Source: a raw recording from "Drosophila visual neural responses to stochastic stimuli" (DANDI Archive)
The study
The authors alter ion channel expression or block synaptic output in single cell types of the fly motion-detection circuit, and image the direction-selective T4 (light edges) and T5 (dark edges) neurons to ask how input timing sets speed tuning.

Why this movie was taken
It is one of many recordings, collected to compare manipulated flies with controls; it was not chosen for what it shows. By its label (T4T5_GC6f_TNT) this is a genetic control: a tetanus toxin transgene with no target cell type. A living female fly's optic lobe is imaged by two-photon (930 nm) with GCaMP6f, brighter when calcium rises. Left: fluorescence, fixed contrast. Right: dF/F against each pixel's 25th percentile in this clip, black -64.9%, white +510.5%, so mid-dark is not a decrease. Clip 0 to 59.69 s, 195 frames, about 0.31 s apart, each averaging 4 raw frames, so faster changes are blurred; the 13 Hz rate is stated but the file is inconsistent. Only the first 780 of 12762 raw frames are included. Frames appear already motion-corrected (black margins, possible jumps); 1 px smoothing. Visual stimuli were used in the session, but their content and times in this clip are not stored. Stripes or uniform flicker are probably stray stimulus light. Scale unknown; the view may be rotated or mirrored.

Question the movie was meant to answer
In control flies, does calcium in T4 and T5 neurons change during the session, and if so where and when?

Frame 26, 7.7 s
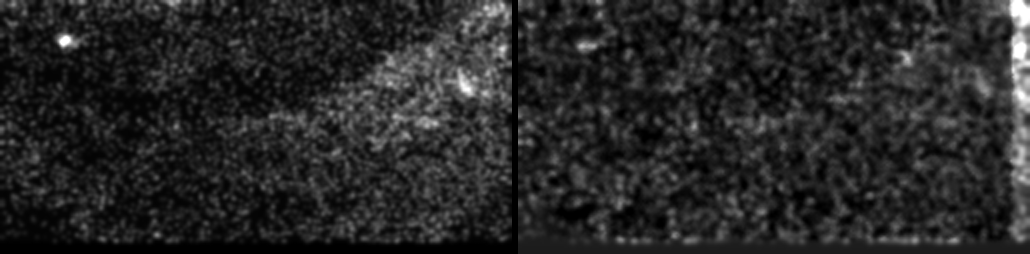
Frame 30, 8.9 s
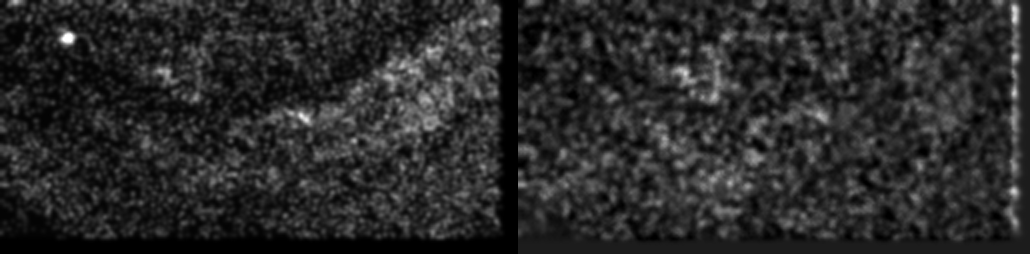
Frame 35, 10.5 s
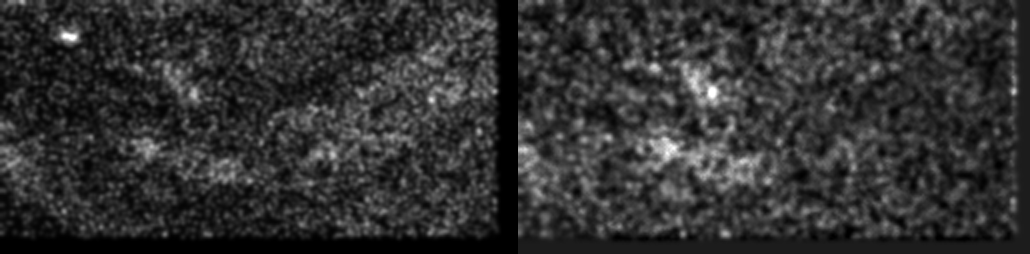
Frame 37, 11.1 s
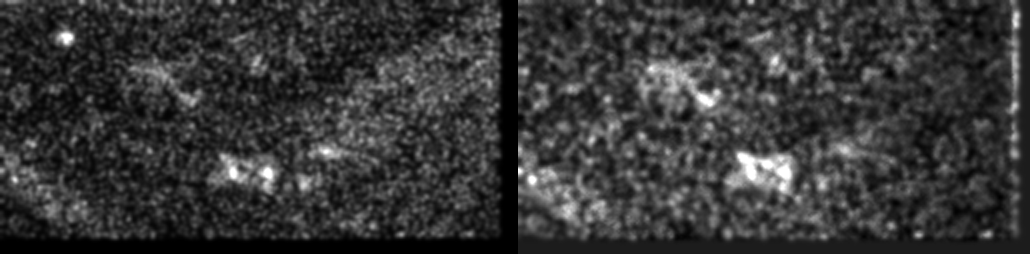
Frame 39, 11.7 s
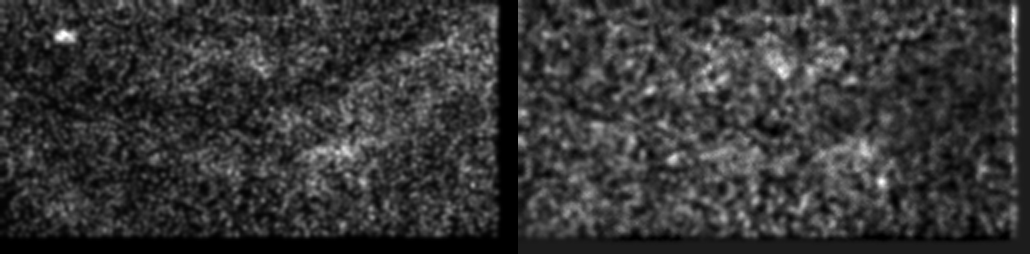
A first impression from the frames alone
The strong opening burst may be the first of a series of dark-phase responses that collapses on later cycles. Seen: the neuropil fires three patchy surges at 0.6 to 4.0 s with no change in stray light, and never fires as strongly again. The stray-light cycle is about 24 s, and the only later neuropil rises (27.1 to 27.7 s and 51.1 to 51.4 s) fall about one and two cycles after the last surge, at sites that belonged to the burst. Inference: the burst may not be only a start-up event. It may be the response to the end of darkening or to a stimulus in the dark, strong once and then heavily reduced by adaptation, calcium channel inactivation or presynaptic depression. Later weak responses at the same phase are not explained by the background. A laser-onset or stimulus-onset response, plus two unrelated small rises, remains possible.

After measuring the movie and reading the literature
A start-of-recording burst, not a proven repeating response
Motion-sensing neurons in one fly's brain were strongly active for the first five seconds of recording, and two other flies of the same type did something similar, but there is no good evidence that the burst returns in weakened form each time the screen goes dark.

What could not be tested comes first. Without the stimulus log, a delay between laser and stimulus, or the remaining 11,982 raw frames, the cause of this burst is open. A matched comparison across flies also narrowed my own first reading.

What is seen: for the first five seconds, part of this fly's T4/T5-labelled neuropil is strongly and patchily active, with peaks at 0.9, 2.5 and 3.7 s, roughly doubling the wedge's fluorescence. Unlabelled tissue, a bright reference spot and stray light stay flat. None of 33 later dark windows matches it. The burst is real.

The proposed series is not supported. The two later rises exist but are small, and lie at different places, left at 27.4 s and right at 51 s. Only the first passes a stricter local test. They are not the only ones: the right patch rises more at 6.8-8.0 s, and others follow at 8.9 and 10.5-12.3 s. The burst's pattern returns at 11% and 13% strength one and two cycles later, and 16% of arbitrary phases do as well. Convincing reduced repeats on both cycles: 0 of 5 other movies.

The background is at its dark floor at time zero but still fading at the same phase later, so in this fly the burst did not follow the usual dimming. In 15982304 that argument fails: its dim tissue starts above the floor.

An exceptional opening burst is present in 3 of 6 movies, namely all three TNT controls; the other control and both manipulated flies do not exceed their own later dark windows. One of these has a 30-pixel shift at the start, so it cannot count for or against. The group is too small to tie the burst to genotype. My best reading, at about 65%, is a start-of-recording response to the laser or the first stimulus frames. Light-cycle timing after file start is similar in 5 of 6 movies, so those two triggers cannot be separated. Movement, ongoing activity or a one-off pattern would explain the three shifting surges at least as well. Adaptation and channel mechanisms are inference only.

Averaging and smoothing cannot make such a burst, but excerpting matters: two and a half cycles starting at the first raw frame cannot tell a start event from a strong first cycle.

The source paper could not be opened and the record is silent. The nearest paper opened, PMC11450186, concerns luminance gain in the same cells, with no such burst in the passages read. What remains new is a description, probably of an ordinary start-up transient. Folding all 12762 frames on the stimulus log would settle it.

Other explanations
(1) First of a series of dark-phase responses that collapses (about 8%). For: two small rises about 24 and 47 s after the last surge, each at a burst site; 15982304's start background does not exclude a dark-going transition there. Against: different site each time; a larger out-of-phase rise at 6.8-8.0 s; 16% of other phases do as well; dark floor at burst onset here; no convincing repeat in 0 of 5 other movies. 
(2) Ongoing activity or a brief one-off pattern that merely overlaps the start (about 15%). For: three shifting surges, 3 of 6 movies without an exceptional burst, further rises to 8.9 s. Against: 0 of 33 later dark windows match it; 3 of 3 TNT controls. 
(3) Fly movement or arousal (about 8%). For: frame-edge offset reaches 505 px at 2.2 s (493 at start) and 511 at 7.7-8.0 s, near two rises; registration shifts up to 4.5 px in frames 2-6. Against: large offsets near 17, 33 and 56 s bring no burst. 
(4) Artefact such as laser ramp or focus settling (about 4% here). For: dim tissue also rises at start in 15983219, 15982559 and 15983335 (1.2-1.35 times), and in 15982475 (1.3-1.7 times). Against here: dim tissue flat at 0.97-1.01, bright spot unchanged, signal patchy.

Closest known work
Nearest paper opened: PMC11450186 (passages). Same: T4/T5, GCaMP6f, two-photon, changing luminance. Different: stimulus-locked gain control; no start-of-recording burst in passages read. Left as new: only the description of an opening burst in 3 of 6 recordings, with no established cause. 
PMC13211874 (opened, passages): T4 responses to full-field ON stimuli and edges; no first-cycle burst in passages. 
PMC8371135 (opened, passages): T5 inputs; a 3 s gray lead-in precedes noise; no start transient in passages. 
PMC5047565 (opened, passages): T4/T5 terminals, baseline averaged before motion; no start burst in passages. 
PMC12648594 (opened, passages): imaging protocol; nothing on laser onset. 
PMC10561787, PMC8711009 (abstracts only): humans see pulsed infrared by two-photon absorption; a lead for laser onset, not a test in flies. 
PMC9474608 (source) and PMC2945246: tried, not available.

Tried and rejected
Rejected for the burst here: stray light, laser ramp, saturation, rigid shift. My earlier claim that all six movies share the burst: withdrawn; a matched test leaves 3 of 6. Earlier claim of the same light timing in all six: narrowed to 5 of 6. Same-phase repeat in other movies: 15982475 has high ratios (0.97, 0.70) but heavy drift and large responses at many phases (30% of phases do as well); 15983219 (0.23) and 15983335 (0.45) are raised at 24 s only, 0.02 and 0.05 at 48 s; 15982304 gives 0.05 and 0.13 with 57% of phases as good. Local-baseline detection finds 6.8-8.0, 10.5-12.3 and 27.4-28.0 s in the neuropil, not 51 s, no negative clusters, and recovers the plainly visible waves elsewhere. Tile maxima are noisy in this dim movie: 90th percentile 1.3 in the burst, 0.9 at 24-28.6 s, 0.7 when quiet. 
Processing: projection from a plane stack does not apply (single plane). Averaging 4 frames and 1 px smoothing blur timing and can hide faster structure but cannot create a patchy five-second burst. Prior motion correction can make edge and small-shift artefacts, not this size of rise. Excerpting is the serious limit: a clip starting at raw frame 1 with 2.5 cycles makes a start event and a strong first cycle look alike. My measurements used fluorescence, not the dF/F panel.

